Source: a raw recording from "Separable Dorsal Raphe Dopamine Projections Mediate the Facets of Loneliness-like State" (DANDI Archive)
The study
The authors ask how dopamine input from the dorsal raphe to the amygdala, and 24 h of social isolation, affect the way central amygdala neurons represent social and non-social stimuli. DAT-Cre mice expressing ChrimsonR (red-light-gated channel) or tdTomato (control) in dorsal raphe dopamine neurons were recorded group-housed, with or without red light, and after isolation.

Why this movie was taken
It is one of many sessions, not chosen for what it shows. Male C370 (ChrimsonR, intermediate rank) was isolated for 24 h; red light off. It moves freely in a three-chamber arena; by the protocol, a juvenile mouse and an object are present, but approach times are not given. Central amygdala neurons express GCaMP7f (brighter when active), filmed by one-photon miniature microscope through a GRIN lens. Left: band-pass filtered, motion-corrected fluorescence. Right: same field minus each pixel's 25th percentile in this clip. An outer ring is the lens rim, which can flicker with motion; dark halos round active cells come from the filter. The clip covers 59.7 s from 7.1 min into a 16 min recording; 200 frames, about 0.3 s each (6 raw frames averaged), so faster changes are blurred. Scale not recorded.

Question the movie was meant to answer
Which central amygdala neurons, if any, change activity during this minute, when, and is any change local or field-wide?

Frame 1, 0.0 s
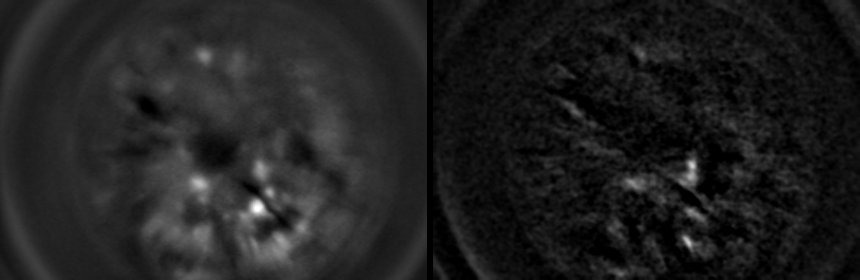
The central amygdala is a mostly GABAergic nucleus whose neurons inhibit one another locally and project to brainstem and hypothalamic targets, turning threat, reward and social cues into behavioural and autonomic output. Dorsal raphe dopamine neurons innervate it, and in other work they respond more strongly to social contact after 24 h of isolation and are needed for the rebound in sociability that follows (PMC4752823). This male has been isolated for 24 h and the red light is off, so any dopamine he releases here is his own. The movie asks which neurons respond as he explores. When a neuron fires, calcium enters through voltage-gated channels and GCaMP7f brightens, then fades over roughly a second or longer as calcium is cleared.

At the start the population is mostly quiet, with weak, local activity. Labelled cells cluster unevenly, brightest around a dark, branching line that is probably a blood vessel, but resting brightness mixes expression, depth and calcium. Over the clip's baseline, only a few sites are raised: a pair of adjoining spots beside the vessel, and a smaller, elongated one beyond it. These could be neurons with moderately raised calcium. The streaks along the vessel's edges more likely reflect slight tissue displacement, so a single frame cannot settle which sites are truly active.

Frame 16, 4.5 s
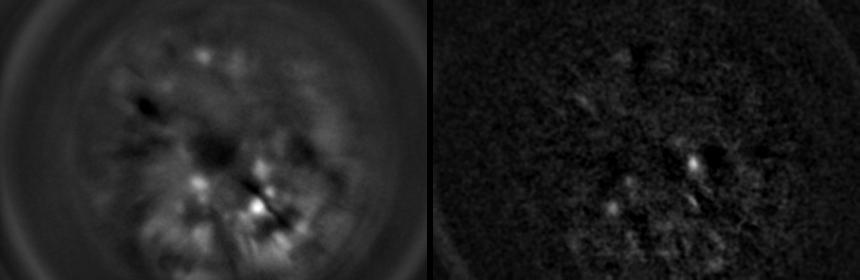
One neuron beside the vessel holds its calcium up for the whole interval, while a second starts to respond on the vessel's other side. The first stays bright and compact through 4.5 s, longer than GCaMP7f would usually glow after one brief burst, so it is probably still firing, although a slow calcium signal in a cell with little spiking is possible. The second is not clearly raised at first, emerges at about 2.4 s and remains as a small round spot, as expected for a modest calcium rise in a cell body. Their staggered timing, with the rest of the field quiet, argues for local recruitment rather than a shared, field-wide drive; whether the juvenile or object triggered it cannot be told.

The earlier pair of adjoining spots now looks more like one active cell: its lower partner waxes and wanes with the vessel-edge streaks, suggesting tissue displacement. The elongated spot beyond the vessel has faded, its origin still uncertain.

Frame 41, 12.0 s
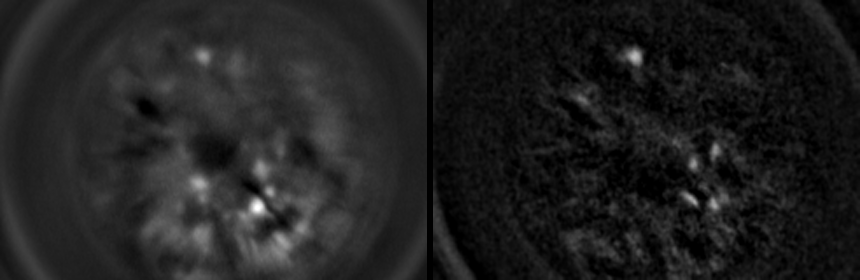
A neuron far across the field from the vessel-side cells now gives the strongest response so far, and two other cells start within about a second of it. The far neuron is quiet at 5.7 s, climbs from about 6.0 s, peaks near 8.4 s and at 12.0 s still holds about two-thirds of that rise. It sits on a spot already visible at rest, so this is probably a labelled cell body. A two-second rise followed by a slow fall suggests repeated spiking that then eases. A fainter, broader source nearby rises between 6.0 and 6.9 s and loses half its signal in about 2 s, perhaps a deeper cell. A cell just outside the persistent vessel-side cell climbs smoothly from about 6.9 to 11 s. Its climb starts before the tissue moves, so calcium explains it better than displacement. The close onsets could mean shared input, but one coincidence may be chance.

The second responder noted earlier fades, while the persistent vessel-side cell weakens but stays visible. Activity is therefore passing between small, separate sets of cells.

From 9.6 s, streaks along vessel edges and at the lens rim indicate tissue movement, probably as the mouse moves. The bright line along the brightest resting cell belongs to that movement.

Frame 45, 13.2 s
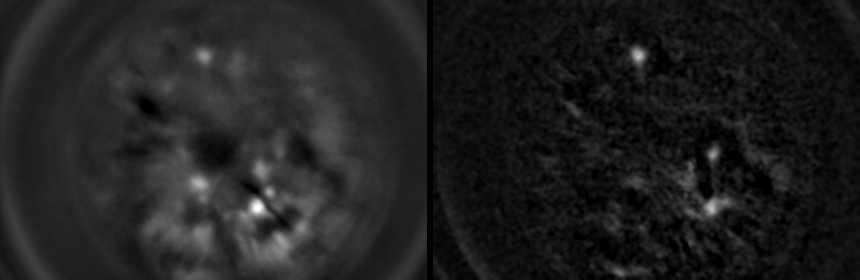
The far neuron stays active rather than returning to rest: its calcium slides only slightly, by about a tenth between 12.0 and 13.2 s. After one brief burst, GCaMP7f should dim faster than this, so the cell is probably still spiking at a slowly falling rate.

The cluster beside the vessel changes for two reasons at once. The streak along the edge of the brightest resting cell and the inner of the two upper spots fade together while the dark gap between them reshapes, as the tissue shifts sideways, probably because the mouse moves. The spot on the vessel's opposite edge, facing the brightest resting cell, instead strengthens and broadens. It was already growing before the shift reversed, and most of its rise remains once the shift is allowed for, so a cell there probably gains calcium while movement distorts its outline. The outer upper spot stays round and steady, as expected of a neuron with raised calcium.

The rest of the field shows only faint, diffuse changes, with no sign of many cells firing together.

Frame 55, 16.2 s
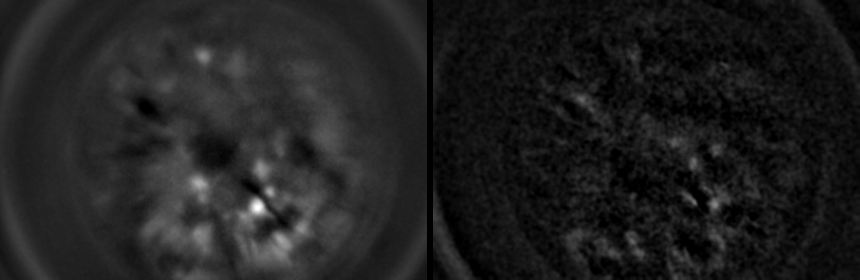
The far neuron lets its calcium run down steadily, from just under 60% of its first-bout rise at 13.2 s to about a quarter at 16.2 s, so it has not fully returned to rest. The decline began near 10 s and shows no sharp break, which fits firing that tapers better than firing that holds and then stops, although slow clearance from a heavily loaded cell would look similar. The cell's resting spot is still visible, so it has not simply left the focal plane.

The outer upper cell beside the vessel also declines gradually, having lost about a third of its peak by 16.2 s, and looks weaker still when the tissue shifts. Two distant cells easing together could reflect a shared loss of drive or rising local inhibition, but one overlap may be chance.

The site on the vessel's opposite edge stays round at 15.3 and 15.6 s, when streaks are minimal, which supports a real calcium signal there. Vessel-edge streaks at 14.7 and 16.2 s again indicate tissue movement, and no new neuron is convincingly recruited.

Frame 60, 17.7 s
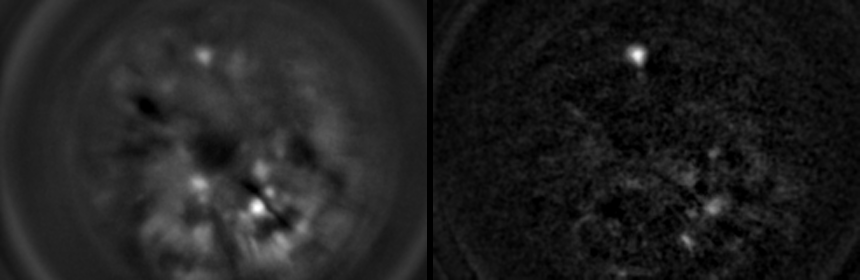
The far neuron starts firing again before its calcium has fully cleared, so its earlier decline was a lull between bouts. Its signal is lowest at 16.2 s, turns upward by 16.5 to 16.8 s and climbs through 17.7 s on the same resting spot. Because GCaMP7f responds quickly to each spike, a climb lasting about a second suggests that spikes are still adding calcium faster than the cell clears it. The onset overlaps the last of the tissue movement, but the signal keeps growing as the vessel-edge streaks fade, so displacement is an unlikely cause.

The elongated source below the cluster, raised in the first seconds, lights up again at the same place. It jumps within about half a second near 17.1 s and persists as the tissue settles, as a burst in a cell or process would do.

The site on the vessel's opposite edge rounds up by 17.7 s as those streaks disappear, consistent with some calcium remaining there. The inner upper spot instead fades with the streaks, as a displacement effect would. Most of the field stays quiet, so recruitment remains local.

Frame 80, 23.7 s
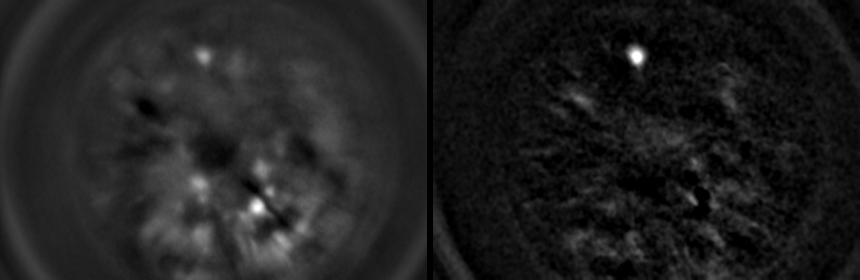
The far neuron carries its second bout to the strongest calcium signal of the clip so far, then begins to ease. Its signal climbs past the 17.7 s level to a peak near 20.1 s and has lost over a third of that height by 23.7 s; the change view is at its brightness ceiling from about 18.3 to 22 s, which makes the response look flat. A rise over more than three seconds means spikes kept arriving, and the slow fall suggests firing that tapers, with either input or the cell's own excitability sustaining it. The climb continues through tissue movement and the cell is still bright when the tissue is quiet at 21.6 s, so displacement cannot explain it.

The widespread patches at 18.6 to 19.8 s are not many cells firing together: bright and dark areas appear side by side along the vessel and mostly vanish by 20.7 s, as tissue movement would produce. The site on the vessel's opposite edge and the elongated source below both fade, so any calcium rise there is ending.

An elongated source well beyond the vessel begins to strengthen from about 22.5 s, the only new candidate as the far neuron eases.

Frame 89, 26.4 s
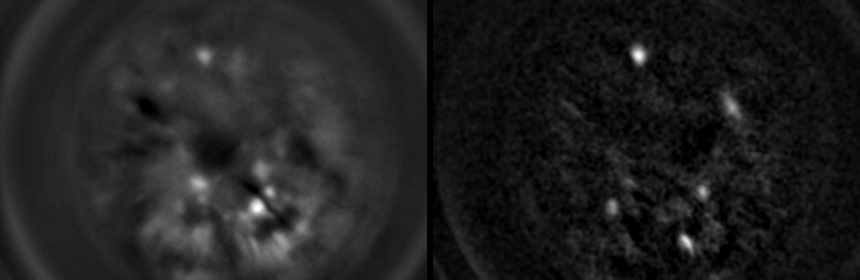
The central amygdala now has a small, scattered group of active cells as the far neuron's second bout runs down to under half its peak by 26.4 s. The elongated source well beyond the vessel keeps strengthening. It is clear at 25.2 s, when the tissue is nearly still, so calcium probably rises there; its shape could be a process or a cell blurred by the lens edge.

A round cell across the vessel from the brightest resting cell emerges from about 25 s and stays compact at 26.4 s, after the neighbouring edge streak has gone. It lies more than a cell's width from the vessel-edge site raised at 13 to 17 s, so it is a different neuron. Two lower sites become compact by 26.4 s. The elongated one sits where a source rose at 17 s, and the other where the second responder appeared at about 3 s. Their return to the same places favours real neurons firing again over chance streaks.

Onsets clustered within about two seconds suggest shared excitation or release from local inhibition, perhaps linked to his behaviour. Most of the field stays quiet, so this is sparse recruitment.

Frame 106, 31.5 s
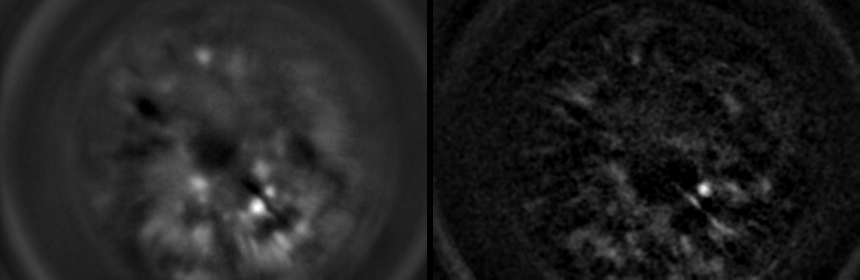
Activity in the central amygdala becomes dominated by the round neuron across the vessel. That cell brightens until about 29 s, then stays compact and strong through 31.5 s while the adjoining vessel-edge streaks come and go. Displacement therefore cannot easily explain it, and calcium held high this long implies repeated spiking.

The far neuron continues the decline of its second bout and is close to baseline by 31.5 s. The elongated source beyond the vessel loses nearly half its signal over the same period. Of the two lower sites, the round one dims from about 28.5 s, while the elongated one stays raised throughout, dipping only as the tissue shifts at 31.5 s; this persistence supports real calcium events.

The far neuron began to fall several seconds before the round cell rose, so inhibition from that cell cannot have started its decline; separate inputs or chance fit as well. Among the broad patches from 28.2 s, most change with the streaks, but one diffuse, elongated patch near the second responder appears at about 28.5 s and fades slowly without jumping, as a deeper, out-of-focus cell might.

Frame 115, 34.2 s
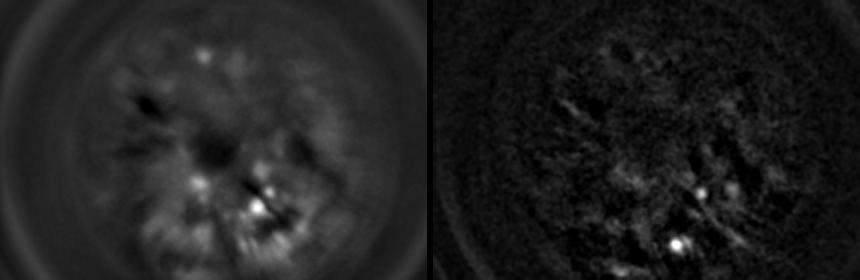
The central amygdala recruits another neuron, below the vessel-side cluster, while the round cell across the vessel begins to ease. The new response is weak at 33.0 s, distinct by 33.3 s and the strongest in the field at 34.2 s. A compact signal that climbs for about a second suggests a burst or train of spikes adding calcium faster than it is cleared. It grows through 33.6 s, when streaks are weak, so displacement is an unlikely cause. The elongated source already raised since about 26 s lies just beside it and remains as a dim shoulder, so it is probably a separate cell or process.

The vessel-side round cell holds until about 33.0 s, then dims, probably as its firing slows. A broader neighbour farther from the vessel rises between about 31 and 32.4 s and persists, making a modest calcium rise plausible, perhaps in a deeper cell.

These staggered, overlapping responses fit separate local inputs better than a common surge. Local inhibition could contribute to the handover but is not shown.

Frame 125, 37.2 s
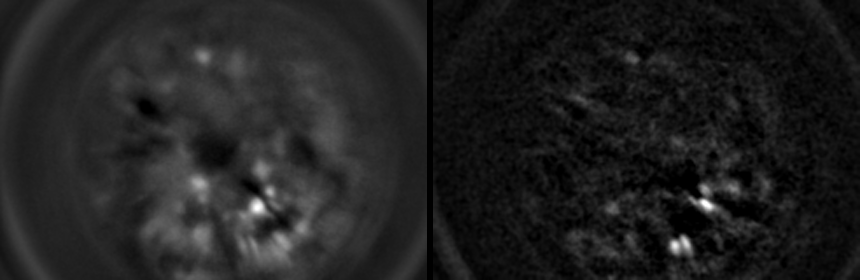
Three more central amygdala sites gain calcium within about a second, while the neuron below the vessel-side cluster eases gradually after about 34.8 s. First, a cell at the vessel's edge climbs from 34.5 s to a peak near 36.0 s, close to where the edge site was raised at 13 to 17 s. The elongated neighbour of the round neuron starts at about 34.8 s and matches it by 35.7 s. The second responder of the first seconds, well away from the vessel, rises from about 35.1 s for at least its fourth event. All three hold signal through 37.2 s while the tissue is fairly still, so calcium explains them better than displacement; the streaked extensions and adjoining dark bands are movement or filter effects around a bright cell. Such close onsets suggest shared excitation, but separate inputs could coincide.

The round cell across the vessel is weaker but still visible, and its broader neighbour eases by 37.2 s, probably as both receive less drive.

The far neuron shows a faint rise from about 36.6 s, too brief so far to call a third bout. Activity remains local.

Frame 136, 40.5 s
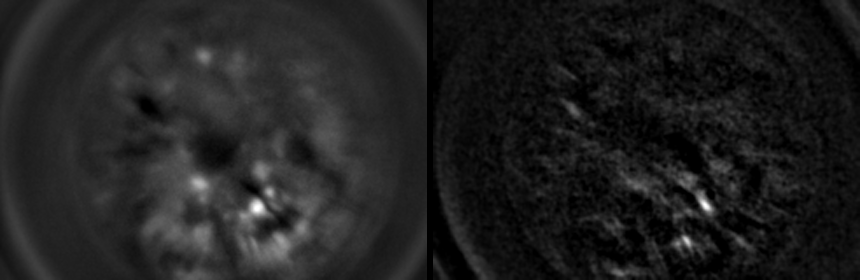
The active group in the central amygdala winds down, with the pair below the vessel-side cluster losing calcium slowly. The round cell dims from 37.2 s, is clearly weaker than its elongated neighbour by 39.0 to 39.9 s, and is faint at 40.5 s. This is slower than GCaMP7f decay after one burst, so its firing probably tapers off. The neighbour stays distinct at 39.9 s, when streaks are minimal, as a real calcium signal should.

The far neuron's faint rise is a brief event: it peaks near 37.8 s, weakens at 38.4 s and is almost gone by 39.0 s, as a short burst would produce, unlike its two sustained bouts.

The cell at the vessel's edge also fades steadily, to about half its peak by 39.9 s. It does so through still and moving moments alike, so this is calcium falling rather than tissue settling. At 40.5 s its image tilts and sharpens among parallel streaks across the field, with the lens rim showing too, so that change of shape is tissue movement, not population recruitment.

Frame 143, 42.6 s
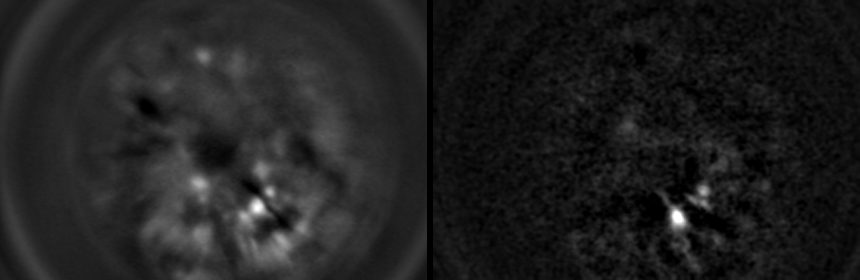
The central amygdala now recruits a strong new responder, a neuron flanking the brightest resting cell beside the vessel. It is barely detectable at 40.5 s, emerges by 40.8 to 41.1 s, climbs steeply through 42.0 s and levels off at 42.3 to 42.6 s. A rise lasting over a second fits a train of spikes adding calcium faster than the cell clears it. The onset overlaps tissue movement, but the signal grows and stays compact as the streaks and lens rim fade, so displacement cannot explain it. A thin extension from the cell may be a dendrite filling with calcium, or residual vessel-edge signal.

Across the vessel, movement had stretched the edge signal into a streak, which breaks up as the tissue settles. The edge cell beneath it continues its decline, to about a third of its peak by 42 s. The weak round spot left at 42.6 s is the neighbouring round cell, which was active from about 25 s and gains a little calcium again between 41.4 and 42.0 s. The elongated source below keeps fading. With the rest of the field quiet, this is local recruitment, its trigger unknown.

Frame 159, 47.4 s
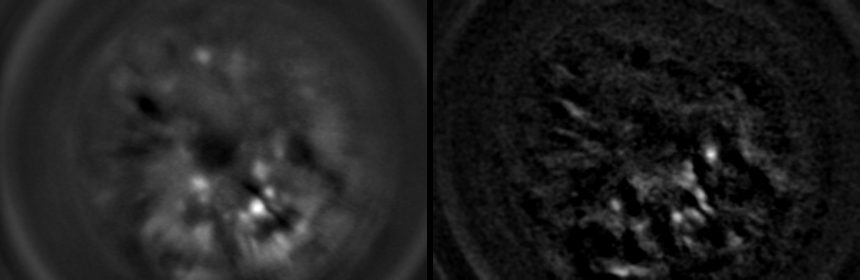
The central amygdala widens its active set as the strong responder beside the vessel eases: it stays bright to about 43.5 s, then dims gradually through 46.5 s, too slowly for clearance after one burst, so its firing probably tapers. Its thin extension disappears by 44.1 s while the cell body is still bright, so it was more likely vessel-edge signal than a dendrite.

Two earlier responders return. The outer cell beyond the round cell across the vessel, active from about 7 to 20 s, appears faintly at 44.1 s and is compact by 45.9 s, when the tissue is nearly still. This climb over more than two seconds suggests accumulating spikes. The second responder of the first seconds, on the strong responder's opposite side, rises between 44.4 and 45.9 s at the same spot as before. The round cell persists through 46.5 s despite changing streaks, strengthening the case for real calcium there.

The overlapping onsets could reflect shared input, but the set is sparse. At 47.4 s, streaks and dark patches across the field indicate tissue movement; both returning cells remain visible, but their brightness, and the strong responder's sharper drop, are less reliable.

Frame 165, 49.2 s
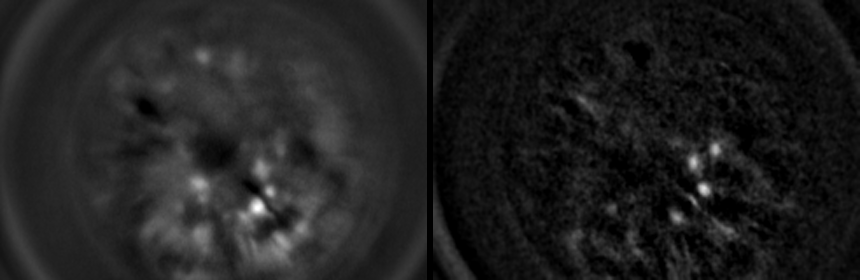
The central amygdala keeps a small cluster of neurons around the vessel active, and the cell that was bright in the first seconds rejoins it. At 48.9 s, when the tissue is almost still, four compact sources remain. The farther neuron beyond the vessel has stayed round throughout and dims only slightly, so it is probably still spiking. The strong responder flanking the brightest resting cell holds most of its calcium through 48.9 s, then weakens.

The neighbour nearer the farther neuron sits on the spot of the persistent vessel-side cell of the opening. Its signal grows steadily through the movement and roughly doubles between 47 and 49.2 s, as accumulating spikes would produce; movement had blurred it into diffuse edge signal. The round cell across the vessel is not newly active: movement distorted it at 47.4 to 48.3 s, and it reappears as the tissue settles. Its small extra rise by 49.2 s may be fresh spiking, but vessel-edge streaks return then and could exaggerate it.

The wider patches of 47.4 s disappear by 48.9 s, confirming displacement rather than a population response.

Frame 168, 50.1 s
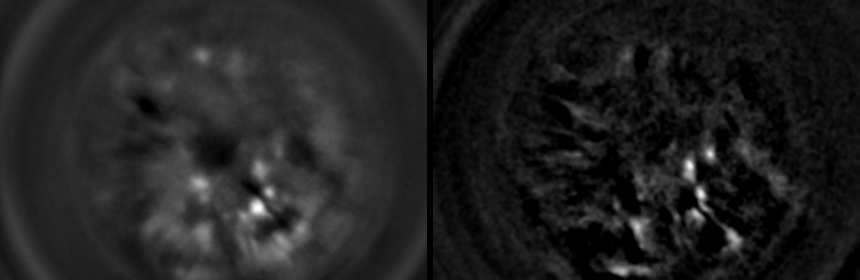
Three neurons across the vessel keep their calcium raised. The round cell and its neighbour stay bright and compact at 49.5 s, when vessel-edge streaks are weaker, and both remain distinct through 50.1 s; probably each fires repeatedly rather than once. The neighbour's several-second climb levels off here, while the farther neuron declines slowly but stays active.

The strong responder flanking the brightest resting cell weakens at 49.5 s and seems almost gone by 49.8 s. The drop is faster than its decline over the preceding seven seconds and coincides with the start of a tissue shift, so displacement probably exaggerates it and it is not good evidence that the cell stopped firing.

From 49.8 s the active cells shift together slightly, while streaks, dark patches and a line along the vessel spread across the field. This is tissue displacement, probably from the mouse moving. The new signals at the brightest resting cell's edge and the vessel's far end arise with it, so they are not convincing recruitment.

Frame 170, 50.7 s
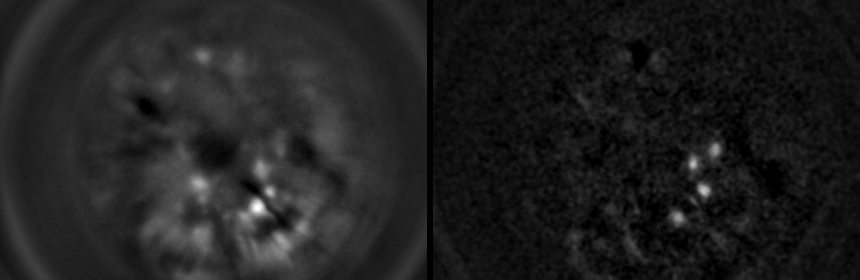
A compact group of four central amygdala neurons around the vessel has raised calcium at 50.7 s, while the rest of the field is quiet. The three cells across the vessel stay distinct as the streaks fade. They did not switch on together: the round cell has been raised since about 25 s, the farther neuron since about 44 s and the neighbour since about 46 to 47 s, so repeated or tapering firing is more likely than one brief burst. The neighbour shrinks from an elongated to a round spot as the tissue settles, so movement had distorted its shape.

The strong responder flanking the brightest resting cell, only faint at 50.1 to 50.4 s, is clear again at 50.7 s as the tissue returns. Displacement had probably hidden a response that has been running down since 42 s, although a fresh burst could raise GCaMP7f this quickly.

The signals at the brightest resting cell's edge and the vessel's far end almost vanish, confirming displacement. Shared input could hold this group active, but its staggered onsets do not require it.

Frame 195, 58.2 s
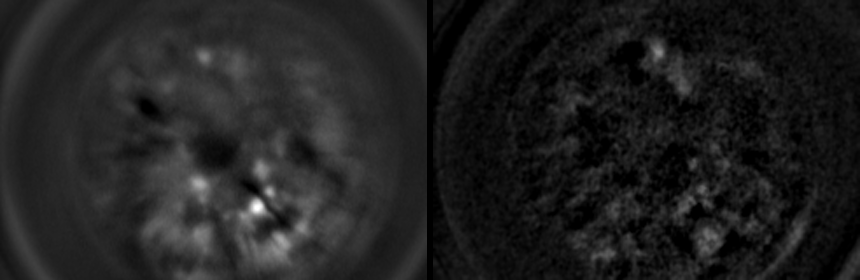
The central amygdala moves activity from the vessel-side group toward sources on the far side of the field. The four vessel-side cells fall together rather than in turn: the farther neuron, its neighbour and the round cell each lose calcium slowly, most of it after 54 s, and remain weakly raised at 58.2 s. The strong responder flanking the brightest resting cell is faint by 55.8 s. This is slower than GCaMP7f decay after one burst, so firing probably tapers.

The far neuron and the broader source beside it rise together from about 51 s, as they did at 6 s; this second pairing makes shared input more plausible. The far neuron peaks near 52.5 s and falls back to its lowest level by about 58 s, so its dark site probably means rest below a baseline raised by its long bouts. The broader source rises a second time at 54 to 54.6 s and persists through changing streaks, perhaps as a deeper cell. A compact spot between them appears within about half a second near 56.5 s and stays, as a burst would produce.

The patches and lens rim at 58.2 s indicate tissue movement. Different onsets suggest more than one input.

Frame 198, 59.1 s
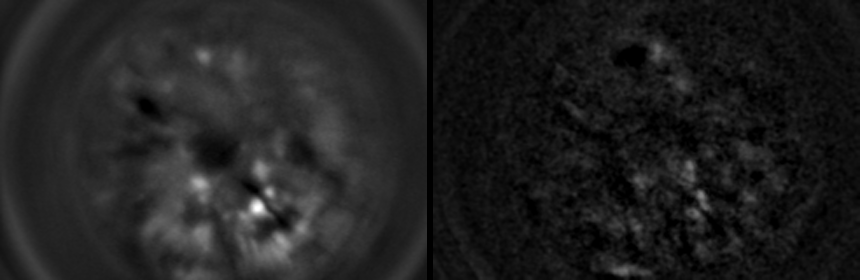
The central amygdala ends the minute with part of its far-side activity fading. The compact spot beside the far neuron is distinct at 58.5 s, when the tissue has largely settled, then loses about a third of its signal by 59.1 s. It has lasted over two seconds and outlived the movement at 58.2 s, so a real calcium rise is likely. The broader source dims only slightly. With different onsets and rates of decline, the two look more like cells with separate drives than a pair losing a common one.

The far neuron's site stays dark as its neighbour fades, which argues against a filter halo alone. The cell is probably silent and below a baseline raised by its own long bouts.

The neighbour cell across the vessel and the round cell keep weak signals at 58.5 to 58.8 s, probably residual calcium or slow firing. The elongation and the paired spots along the vessel at 59.1 s arrive with streaks elsewhere, so tissue movement explains them better than renewed recruitment. Few cells are active, and no set of neurons across the field fires together.

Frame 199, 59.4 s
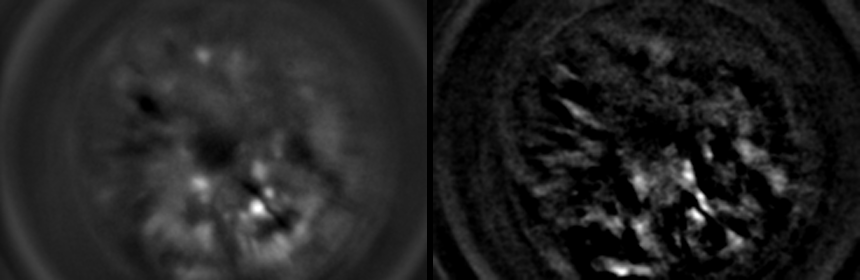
The central amygdala shows no convincing new recruitment at 59.4 s. Bright patches appear across much of the field within one 0.3 s frame, but they alternate with dark gaps in parallel streaks and come with the lens rim, as the largest tissue shift of the minute would produce, probably when the mouse moves. A shared burst of firing should instead brighten separate round cell bodies without darkening the tissue between them. The strongest signals follow both edges of the vessel, including the flank of the brightest resting cell, where the paired spots of 59.1 s merge into a line. Some spiking could be hidden beneath this shift.

On the far side, the broader source and its compact neighbour sink to a faint blur, continuing their decline, although movement makes its speed unreliable. The dark patch at the far neuron's site is displaced with the tissue but remains, and the cell's own brightness hardly changes, so rest below a baseline raised by its long bouts is still the better reading.

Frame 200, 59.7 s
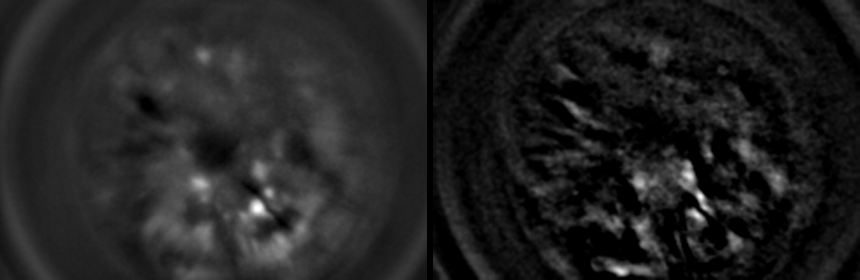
The central amygdala ends the clip without convincing new recruitment. The bright patches of 59.4 s keep nearly the same arrangement at 59.7 s and mostly dim together, including those on both flanks of the vessel and the broad patches farther out. Such a uniform, partial fade fits tissue starting to settle after a shift better than separate neurons clearing calcium at their own rates. The line along the vessel still joins any signal from the round cell and its neighbour, so weak firing there cannot be excluded.

On the far side, the broader source remains a faint blur, and the far neuron's site stays dark beside its compact neighbour, consistent with a cell at rest after its long bouts.

Over the minute, convincing activity involved small, changing sets of cells, several of them returning more than once, with mostly staggered onsets and never many cells across the field at once. The band-pass filter removes any smooth, field-wide glow, so a diffuse common rise cannot be ruled out. What triggered the responses cannot be told without the behaviour.

